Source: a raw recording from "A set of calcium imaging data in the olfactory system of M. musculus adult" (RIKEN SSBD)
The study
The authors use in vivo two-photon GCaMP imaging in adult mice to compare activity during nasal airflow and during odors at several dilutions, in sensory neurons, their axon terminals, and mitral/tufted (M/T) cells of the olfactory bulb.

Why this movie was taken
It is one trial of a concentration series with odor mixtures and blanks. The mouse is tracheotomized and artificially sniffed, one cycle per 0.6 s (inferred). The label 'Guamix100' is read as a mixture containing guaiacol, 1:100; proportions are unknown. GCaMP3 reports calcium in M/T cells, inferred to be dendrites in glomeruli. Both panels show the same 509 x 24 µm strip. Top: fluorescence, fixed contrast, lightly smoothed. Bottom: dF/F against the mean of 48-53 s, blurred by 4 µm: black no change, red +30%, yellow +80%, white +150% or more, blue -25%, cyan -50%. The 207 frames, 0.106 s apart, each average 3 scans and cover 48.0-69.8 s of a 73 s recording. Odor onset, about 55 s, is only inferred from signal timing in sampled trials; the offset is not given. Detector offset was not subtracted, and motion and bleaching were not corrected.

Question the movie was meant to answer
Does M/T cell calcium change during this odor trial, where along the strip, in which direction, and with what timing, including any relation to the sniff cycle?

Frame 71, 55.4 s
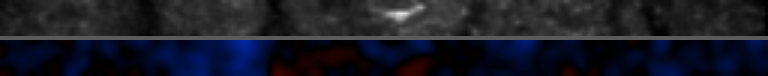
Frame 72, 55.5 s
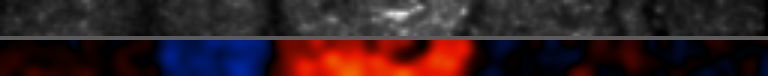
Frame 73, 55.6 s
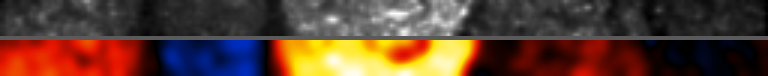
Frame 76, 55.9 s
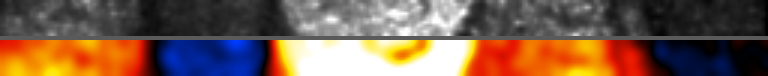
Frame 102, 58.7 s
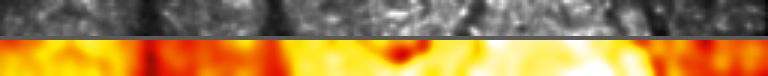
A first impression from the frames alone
The same dendrites go down, up, down and back toward baseline in one odor trial. Seen: calcium falls to about 15% below baseline by 55.9 s, reverses near 56.3 s, climbs to peaks of 54-60% that do not adapt, drops below baseline at 62.1 s, and largely recovers while the centre stays high. The notes report only suppression in the two weaker guaiacol trials. Inference: sign here depends on time as well as dose, so one averaged response value would hide both phases. Slow recruitment of an insensitive receptor on top of suppression could do this, and suppression may be lost sensory drive rather than lateral inhibition. Recovery with the centre still excited argues against inhibition that simply tracks the centre.

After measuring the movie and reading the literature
One glomerulus dips, rises, dips during one odor
In one mouse, one patch of smell-relay cell branches was first quieted by a strong odor mixture, then excited breath by breath, then quieted again when the odor ended; this full sequence appeared in two of four odor trials, while two weaker doses only quieted the patch.

First the limits: one mouse, one domain, one trial per condition, and no same-condition repeat, sensory-input recording or single-component trial. The observation is firm; the mechanism is not tested.

Mitral and tufted cell dendrites here pulse at about 1.67 Hz with the artificial sniff before any odor. In the domain between far left and centre, the odor first removes this activity. In the 1:100 guaiacol-mixture trial calcium falls to -15% (lowest one-sniff mean -12%, pre-odor range -3 to +2%), turns up at 56.2-56.3 s, climbs sniff by sniff to 62%, falls to a one-sniff minimum of -16% near 63 s and is at -1% by 67.5-69.5 s with the centre still near +90%.

Display and averaging do not explain it. Phase-matched frames show the dip, re-baselining keeps all three phases, and 44 of 44 small blocks go down, up, down, though smoothing links neighbouring blocks. Drift is about 0.4 um and neighbour subtraction deepens the dips. Amplitudes, unlike signs, depend on the unsubtracted offset.

The early dip occurs in 4 of 4 odor trials and not in the blank. The full sequence occurs in 2 of 4: this one and, more weakly, acetophenone mixture 1:300. At 1:2700 and 1:8100 the domain stays suppressed during the odor and sniff locking falls from 10-12 to 1.8-4.4. I infer a sensitive fast suppression overridden by a slower, less sensitive excitation (about 50%).

Where suppression arises is open: reduced sensory drive and glomerular inhibition both fit. Inhibition that simply tracks the visible centre does not, as the first reader argued. The second dip is less clear. It follows a rise in 2 of 2 trials and is absent in 2 of 2 without one, but stimulus strength is confounded, and three other excited domains show no undershoot in 0 of 12 cases, while the far-left shows one in 4 of 4. The blank's late fall of up to -7% may contribute, and Acp300's second dip is brief. Gua8100 has a falling baseline that shrinks its dip without removing it.

Glomeruli suppressed at low and excited at high dose are known (92 in PMC11908152), as are biphasic and slowly facilitating inputs (PMC8059884). What remains new is only the form: the reversal played out within one odor pulse in one domain. The likely source paper could not be read and may plot this trial. I score it as a well-measured new case of a known kind.

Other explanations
EARLY DIP. (1) Peripheral: a component antagonises the receptor or removes airflow-driven sensory firing, about 45%. For: loss of sniff locking; published M/T suppression is usually accompanied by suppressed glutamate (PMC8059884). Against: inhibition in the glomerulus would look the same; anesthetized data in that paper show more suppression in calcium than in glutamate (17% versus 7% of significant responses). (2) Lateral or feed-forward inhibition, about 45%. For: starts within about 0.1-0.2 s of the centre's rise. Against a simple centre-driven form: in Gua100 the domain recovers from -16 to -1% with the centre at 80-92%. Unseen glomeruli could drive it. (3) Artefact (motion, spill, valve airflow, baseline choice), under 5%: the blank goes up, not down, at onset. 
SECOND DIP. (4) After-effect of the domain's own excitation, about 40%. For: 2 of 2 trials with a rise have a trough, 0 of 2 without (minima -1.9 and +2.0%); the far-left domain undershoots in 4 of 4 odor trials. Against: centre, right and far-right domains, excited in 4 of 4 trials, show no undershoot (0 of 12 domain-trials; lowest -1.7%), so it is not general, and dose or odor load is confounded with the rise. (5) Residual odor falling back through a suppressive dose, about 30%. For: centre rebounds to +90% after offset in Gua100. Against: far-left, excited at low dose, is at -10% and unlocked then. (6) Renewed inhibition from the rebounding centre, about 20%. For: coincides with the start of the rebound (66-80% at 62.5-63.5 s). Against: recovery while the centre stays high. The blank's own late fall, at most -7.4%, may contribute part of the second dip.

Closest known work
PMC11908152 (opened, passages; 2025 preprint, awake mice, M/T glomeruli) is nearest. It counts 92 'decreasing-increasing' glomeruli, suppressed at low and excited at high concentration, and models them by inhibition that dominates before strong activation. Same: sign reversal with dose in one glomerulus. Differs: one amplitude per concentration, a model without temporal dynamics, and no within-trial down-up-down sequence in the passages read. 
PMC8059884 (opened, passages): suppressive and biphasic glutamate responses (3.5%, 26/748 pairs), slow facilitating responses recruited at higher dose while the most sensitive glomerulus adapts more; cites older work on excitation-suppression sequences across inhalations. Differs: this three-phase order beside its dose series was not seen in the passages read. 
PMC7335155 (opened, passages): antagonism in odor mixtures in sensory neurons; bears on rival 1. 
PMC13116878 (opened, passages): basal glomerular activity includes airflow-evoked firing. 
PMC3610170 (opened, passages): sniff-linked M/T dynamics; no equivalent found. 
PMC4585128 (abstract only): habituation from reduced input; a lead for the second dip. 
Left as new: the temporal form, meaning that a dose-type sign reversal is seen within one odor pulse, in one domain.

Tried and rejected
Drift and saturation: negligible. Neighbour spill: dips deepen and the rise keeps its own peak. Mixing of oppositely signed parts by domain averaging: 44 of 44 blocks follow the sequence. Ordinary sniff troughs: phase-matched frames remain lower. Baseline choice or slow trend: all three phases survive re-baselining. Three-scan averaging (0.106 s) cannot make the sequence, since it spans many sniffs of about six frames each. Excerpt: the movie ends at 69.8 s of 73, so full recovery beyond that is unseen. Simple tracking of the centre: rejected. A general rule that excitation leaves an undershoot: rejected, 0 of 12 in centre, right and far-right. First reader's note on the weaker guaiacol trials: right for the odor period, with post-odor rebounds (raw peaks 12 and 15%); Acp300, which repeats the sequence, was not mentioned.

